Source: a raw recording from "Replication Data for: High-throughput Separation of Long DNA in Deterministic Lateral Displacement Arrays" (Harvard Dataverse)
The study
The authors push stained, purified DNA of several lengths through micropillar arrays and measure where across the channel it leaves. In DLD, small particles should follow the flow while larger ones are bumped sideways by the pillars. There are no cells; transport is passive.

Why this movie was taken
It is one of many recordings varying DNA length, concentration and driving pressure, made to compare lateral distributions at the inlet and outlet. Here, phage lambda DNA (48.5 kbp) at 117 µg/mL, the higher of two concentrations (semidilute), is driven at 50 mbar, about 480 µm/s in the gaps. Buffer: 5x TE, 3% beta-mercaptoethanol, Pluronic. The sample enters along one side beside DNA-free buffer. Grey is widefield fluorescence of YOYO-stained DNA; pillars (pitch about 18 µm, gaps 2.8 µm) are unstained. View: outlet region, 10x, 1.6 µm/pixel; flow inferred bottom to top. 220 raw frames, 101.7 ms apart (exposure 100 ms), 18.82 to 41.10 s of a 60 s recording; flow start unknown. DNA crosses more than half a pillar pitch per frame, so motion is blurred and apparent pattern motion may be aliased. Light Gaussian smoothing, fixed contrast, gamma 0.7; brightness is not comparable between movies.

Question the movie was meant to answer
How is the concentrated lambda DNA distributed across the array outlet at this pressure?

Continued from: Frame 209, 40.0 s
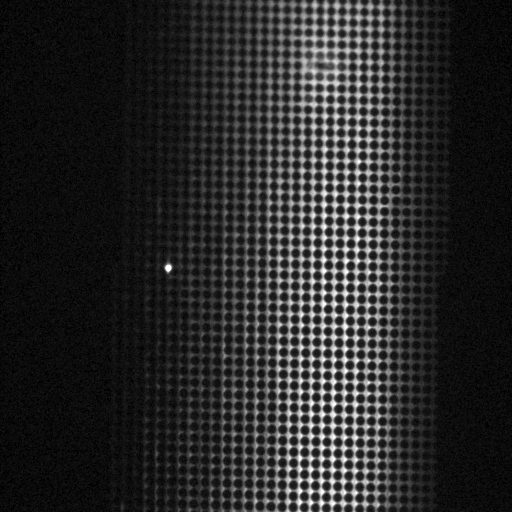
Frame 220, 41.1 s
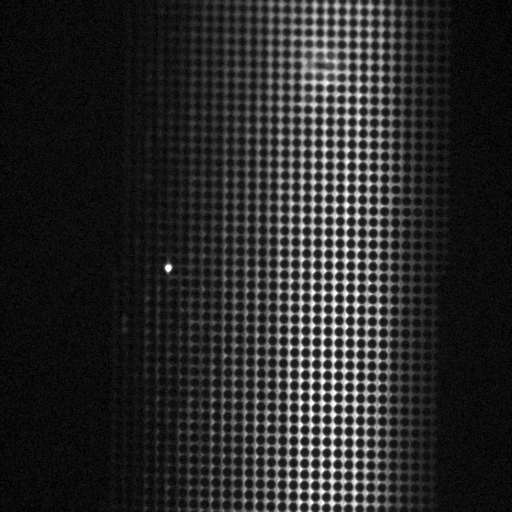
The DNA stream ends the recording much as it began, while one last isolated object samples its far edge. A YOYO-stained streak enters the second lane from the sparse-side wall and moves steadily downstream, covering about 300 µm in 1.1 s, or roughly 265 µm/s. Another object took about 210 µm/s in the same lane, so the lane alone does not set the speed. Motion blur alone would give a streak about 27 µm long, close to what is seen, so the object itself is short: probably a single partly stretched molecule or a small clump. It holds its lane past some 16 pillars, ending before it reaches the wall step, too short a path to identify its mode.

For the original question, DNA leaves in a broad band peaking away from the nearer wall, with a long sparse tail whose edge is again as rich as at the start. Parcels in the band still keep to their lanes between pillar columns while the walls step across, so DNA seems to be bumped relative to the average flow here. How much was bumped upstream still needs the inlet profile. The lodged spot and hazy patch are unchanged.

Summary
Pressure carries stained lambda DNA through a pillar array, where shear in the gaps probably keeps coils stretched while crowding makes neighbours interact. From 18.8 to 41.1 s the stream stayed near steady state: a dense band, a steep flank toward the nearer wall and a long sparse tail held their places. Most DNA moved downstream at about 165 µm/s in the densest lanes and 190–205 µm/s in the inner tail, so the view was refilled four to five times. Richer and poorer parcels, differing by 5–10% in the core, rode down single lanes; no band-wide wave, sideways shift or progressive clogging was resolved. The clearest slow change was at the tail's edge: the fourth and fifth lanes from the far wall were rich until about 24 s, fell to roughly half by 33–36 s and refilled by 40 s. Brighter isolated objects moved at about 265–285 µm/s (26.5–29.3 s, 40.0–41.1 s). Another sped up from 210 to nearly 400 µm/s past a step in the far wall (33.3–36.0 s), and a trace in the outermost lane was turned inward there at 35.7 s. An intense spot, probably a lodged aggregate, a tiny point in the tail and a hazy patch stayed put throughout.

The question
At this outlet, concentrated lambda DNA forms a broad, asymmetric, single-peaked distribution. Its peak lies roughly a third of the channel width from the nearer wall, with less DNA against that wall and a tail thinning almost to the other. The frames at 18.8, 24.4, 30.1, 34.6 and 41.1 s all show it, so the distribution is stable. Fluorescence ranks the lanes but does not give calibrated concentrations. Two findings favour bumping as the cause. Parcels keep their lane over 36 pillars, although fluid should have shifted about 0.7 of a lane. And in recordings of dilute DNA the peak lies against the nearer wall at 2000 mbar but about 15, 20 and 40% of the width away at 1000, 500 and 100 mbar. The movie does not show how far DNA was bumped upstream; a wide inlet stream could contribute, so the inlet profile is still needed.

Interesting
1. DNA keeps to its pillar lanes while the channel walls step sideways, and its peak lies away from the nearer wall in every frame. Molecules may be bumped for differing fractions of their journey, because stretching and crowding change their effective size. Confidence: high for the profile, moderate for bumping, since bright clumps may dominate the parcels and the band's edges may drift by about half a lane. Test: compare inlet and outlet profiles with dilute DNA and rigid beads, and track sparsely labelled molecules over hundreds of pillars.

2. Parcels vary almost independently in neighbouring lanes, and the tail's edge thins and refills over many seconds. Entangled DNA may travel in rich parcels, or the supply may be uneven; the travel along lanes argues against a wave across the band. Confidence: high for the parcels, low for their origin. Test: image the inlet and outlet together while varying concentration and pressure.

3. DNA in the densest lanes moves about 15–20% slower than in the inner tail, as higher viscosity would predict, though position within a lane or depth could also matter. Confidence: moderate for the difference, low for the cause. Test: add tracer beads and measure fluid speed lane by lane at several concentrations.

